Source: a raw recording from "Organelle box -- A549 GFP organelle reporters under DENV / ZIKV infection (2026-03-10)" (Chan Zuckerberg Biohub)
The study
Live human A549 lung adenocarcinoma cells, each well carrying one GFP-tagged organelle marker (NPM1, H2BC21, ACTB, SLC3A2 or G3BP1), were imaged in 3D every 6 h on a spinning-disk confocal, with Dengue virus, with Zika virus, or in two uninfected control wells.

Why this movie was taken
It is one of 16 Zika fields with the H2BC21 marker (well D2), part of a collection for comparing organelles across infection conditions; it was not chosen for what it shows. Left: GFP-H2BC21, a chromatin marker, as a maximum projection that may not span the cells' whole depth (gamma 0.7; the brightest parts can saturate). Right: label-free phase reconstructed from brightfield, one plane. Scale 0.353 µm per pixel. Four frames, at 0, 6, 12 and 18 h after the first; filming began a few hours after virus was added, exact delay and dose not given. No channel reports which cells are infected. Cells can move, divide or detach unseen between frames. Bleaching, drift and focus are uncorrected. Fields of one well may overlap and are not independent replicates.

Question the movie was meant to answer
Do the chromatin marker, nuclear shape, cell number or cell appearance in phase change over 18 h in a Zika-exposed well, and if so, how does this compare with the uninfected and Dengue wells?

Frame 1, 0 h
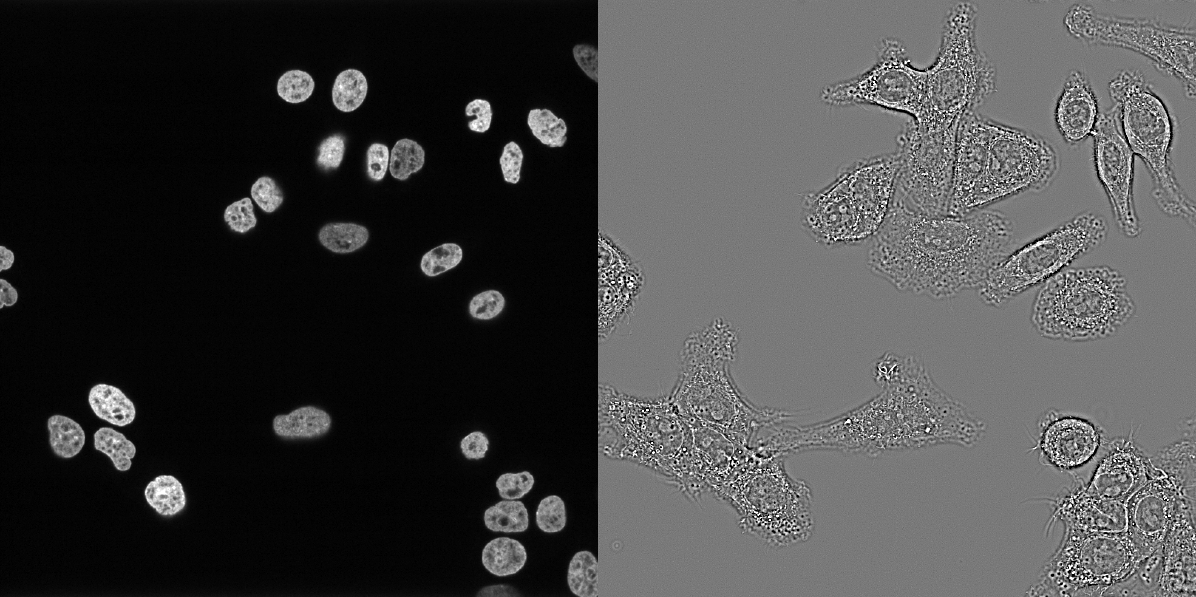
These are A549 lung carcinoma cells, an epithelial line that spreads, crawls and divides roughly daily. GFP-H2BC21 is a histone H2B that packs into nucleosomes, so it maps where DNA lies and how densely. Zika is an RNA virus that, in other work, replicates on remodelled ER membranes in the cytoplasm, although its NS5 and capsid proteins can also enter the nucleus (PMC6971992). Nuclear change could therefore come from these proteins, or indirectly through stress, interferon signalling, cell-cycle disturbance or death. The experiment asks whether chromatin, nuclear shape, cell number or cytoplasm change over 18 h.

Hours after virus was added, the population looks largely healthy and in interphase. Of about 28 nuclei, five cut by the field's edge, nearly all keep sharp borders, with chromatin excluded from dark holes, the larger ones probably nucleoli, and dense flecks that are probably heterochromatin. No metaphase plate or fragmented nucleus is evident. One coarse, bright nucleus in the lower-left cluster might be entering prophase. Widely spread cells have dimmer nuclei, perhaps because flattening thins the chromatin, though histone-reporter expression may also vary. A few nuclei are notched or lobed, a common feature of cancer lines and so not evidence of infection.

Most cells are adherent with granular cytoplasm, in loose islands with open space to grow into. One is rounded beside the lower-right cluster but retains a small, textured interphase-like nucleus, so it may be newly divided, poorly attached or stressed. Which cells are infected is unknown.

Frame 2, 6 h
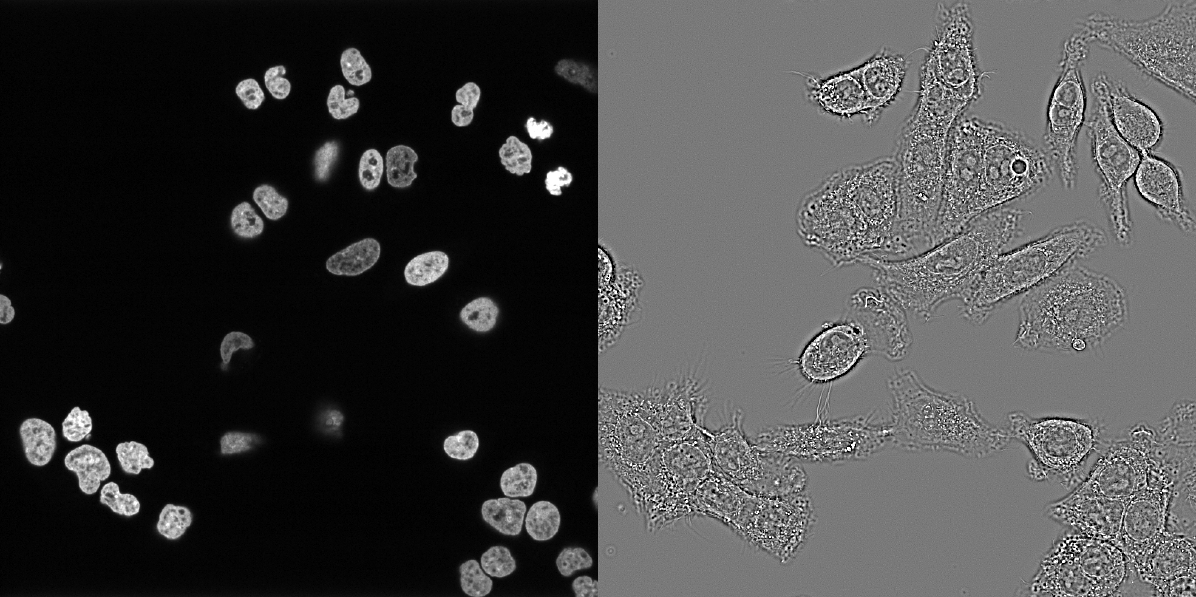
The population is proliferating strongly: nuclei rise from about 28 to about 36, and about seven cells have probably divided within 6 h. One division is clearly caught. The broader of the elongated cells at upper right has become two cells joined by a thin bridge, each holding a very bright, compact H2B mass, while its slender neighbour stays undivided. This is late mitosis: sister chromatin is still condensed and abscission is unfinished. It is not the scattered fragmentation of apoptosis. Elsewhere single large nuclei give way to smaller pairs. Both top cells now have two nuclei each, and the two large bright nuclei of the lower-left cluster, including the possible prophase nucleus, are probably replaced by four crenated ones (about 200 to 120–140 µm² each). The central flat cell has also probably divided, since two flat cells lie end to end in its place; their nuclei are dim and blurred, probably partly outside the projected depth.

The formerly rounded cell at lower right has begun spreading, which argues against it dying. A large round vesicle beside a nucleus at upper centre coincides with a new dent, so it probably presses on the envelope; a vacuole or engulfed debris would fit. A compact cell with fine fibres and a dim, crescent nucleus now occupies central space that was empty at 0 h. It probably crawled in or settled there, and may be deformed or stressed. Neither change identifies Zika infection.

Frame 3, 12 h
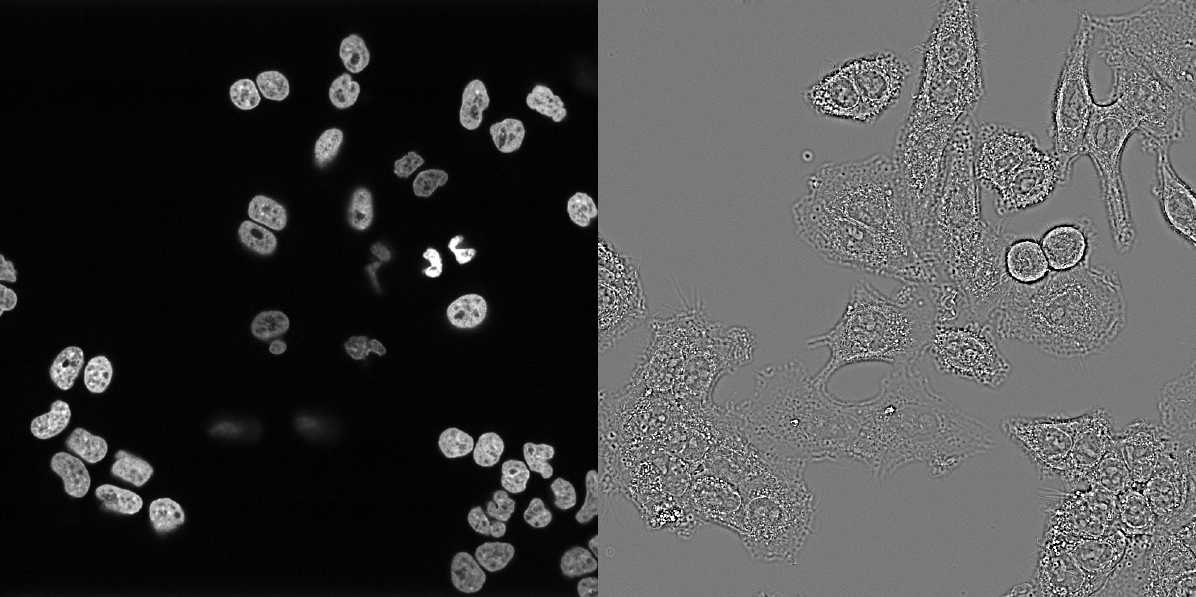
Cells keep proliferating, and nuclei rise from about 36 to about 45, many in the two lower clusters. At lower right, about eight small nuclei, some in close pairs, now lie where four lay, so several divisions are likely. Two rounded sister cells at centre right hold bright, curved chromatin masses with hollows facing away from each other. The furrow between them has fully closed in while chromatin is still condensed, which fits telophase; their mother was probably the elongated cell there at 6 h. The earlier mitotic pair apparently exited: dimmer, lobed interphase nuclei lie nearby, so chromatin has decondensed.

Where the dented nucleus and round vesicle were, there are now two small dim nuclei and no visible vesicle, so that cell probably divided.

At centre, the compact crescent-nucleus cell and a flat cell with one large, smooth, dim nucleus can no longer be followed with certainty, and three dim nuclei lie nearby. One, in a spread cell, has a small satellite, perhaps a micronucleus; if this is the former compact cell, spreading weakens the stress reading. The second is misshapen, inside a small granular cell. The third is blurred and in pieces, close to where the flat cell's nucleus lay. A faulty division of the flat cell would fit, but so would early death or a nucleus partly outside the projected depth; Zika cannot be assigned without the controls. No widespread rounding or loss appears.

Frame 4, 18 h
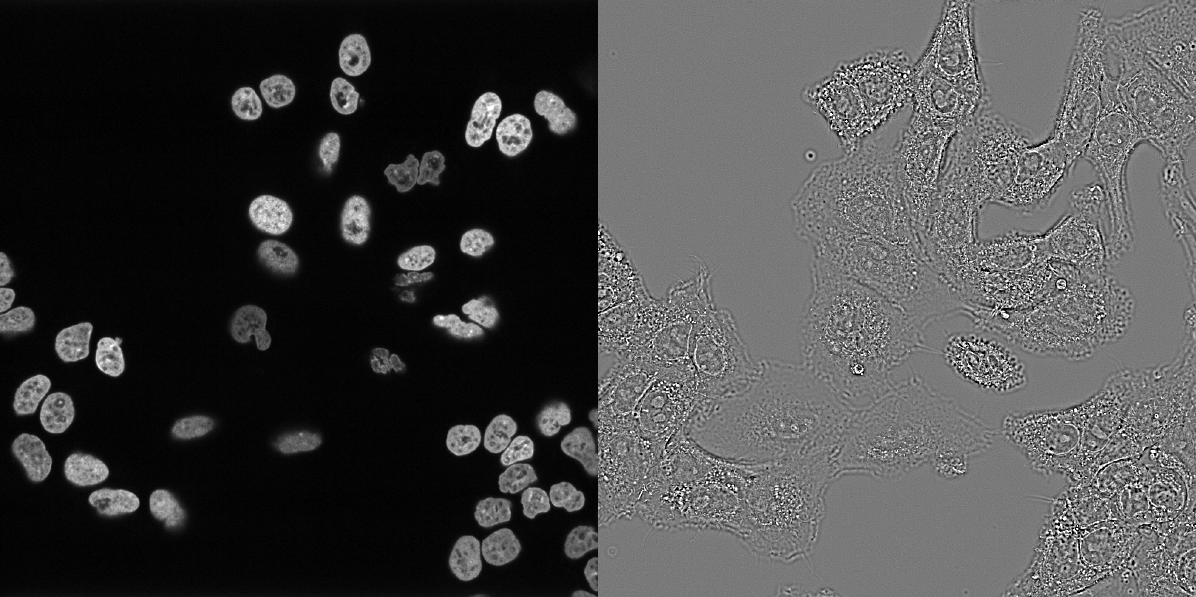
The population stays mostly in interphase, and proliferation looks slower: I count about 48 nuclei against about 45, with no clear mitotic figure. Many nuclei here probably arose by division within the past 18 h. With A549 cells doubling in about 24 h in other work (PMC7781920), few of these young daughters would yet be due to divide, so slowing need not mean arrest. Six-hour sampling could also miss brief mitoses. The telophase daughters have probably respread among their neighbours, where two smooth nuclei with decondensed chromatin now lie, so that division apparently finished. Beside them, the flat cell's single nucleus is replaced by two closely apposed ones, so it probably divided or became binucleate.

In the central spread cell, the satellite now joins the main nucleus through a neck. My micronucleus reading is therefore weaker; a lobe whose link was unseen fits better. The two blurred nuclei of the flat cells below have become sharp, probably because they entered the projected depth, so this is not chromatin change.

Dim, broken-looking nuclei persist at centre. One sits in a compact, granular cell now isolated from its neighbours, which suggests stress, early death or earlier faulty mitosis. The dim pair above has scalloped borders, yet its cells have spread. Overall, 18 h brings no widespread chromatin collapse or cell loss; attributing these few abnormalities to Zika requires the control and Dengue wells.

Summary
A549 cells spread, crawl and divide while GFP-H2BC21, built into nucleosomes, reports the packing of their DNA. At 0 h, about 28 nuclei were mostly interphase, with dark holes (probably nucleoli) and dense flecks. By 6 h there were about 36: several single nuclei had given way to smaller pairs, and one late-mitotic pair held condensed chromatin while a thin bridge still joined the cells. By 12 h there were about 45, and another pair was in telophase. At 18 h there were about 48 and no clear mitosis. Both caught divisions probably finished, because decondensed nuclei later lay near each site, though identities are inferred across 6 h gaps. The slower late rise is weak evidence of arrest: many nuclei were young daughters not yet due to divide, mitoses are brief, counts are approximate and cells can migrate. The flat cell beside the 12 h telophase pair may itself have divided, as two close nuclei replace its single one at 18 h. Cells spread from about half to two-thirds of the field, while a few central nuclei became misshapen or fragmented-looking.

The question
The movie answers this partly. Nuclei rose from about 28 to 48 (all four frames), which probably reflects division plus some migration. Most kept interphase chromatin texture; bright condensed masses at 6 and 12 h were mitotic. Nuclear shape changed clearly in only a few cells, with dim, irregular or fragmented-looking nuclei at centre at 12 and 18 h. In phase, cells spread and merged into larger islands; some became compact and granular, without widespread rounding or loss. No Zika effect can be assigned: infected cells are unmarked and dose is unknown. A limited comparison with other fields agrees. Nuclei rose about 1.7-fold here, 1.4-fold in a second Zika field and 1.4–1.7-fold in three uninfected fields; a Dengue field rose about 1.5-fold by 12 h, but its 18 h image is too degraded to use. Dim or misshapen nuclei also occur in uninfected fields. These few fields cannot exclude a small effect. In other work, wild-type A549 kept their confluency for 6 days at a low Zika dose, with apoptosis reported at 48 h after a high one (PMC7349056), so 18 h may be too early for death.

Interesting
1. The most misshapen central nuclei are also dim. The scalloped pair (12–18 h) lies where a dim nucleus sat at 0 and 6 h, so low reporter expression may be inherited rather than chromatin lost. Moderate confidence for this pair, low for the others. Test: DNA dye, lamin and viral-antigen staining, with lineage tracking every 10 minutes.

2. Some small, paired nuclei that appear newly divided are hooked or notched at 6 h, and the nuclei in the same places at 12 h are rounder. Daughters may reassemble lobed envelopes and then smooth them as nuclei expand. Moderate confidence. Test: image H2B with a lamin or envelope marker through mitotic exit.

3. The compact upper cell has one nucleus at 0 h, then two close together at 6, 12 and 18 h, within one granular outline. They could be sisters that stay attached, or a binucleate cell after failed cytokinesis. Low confidence. Test: a membrane marker, and binucleation rates across all wells.

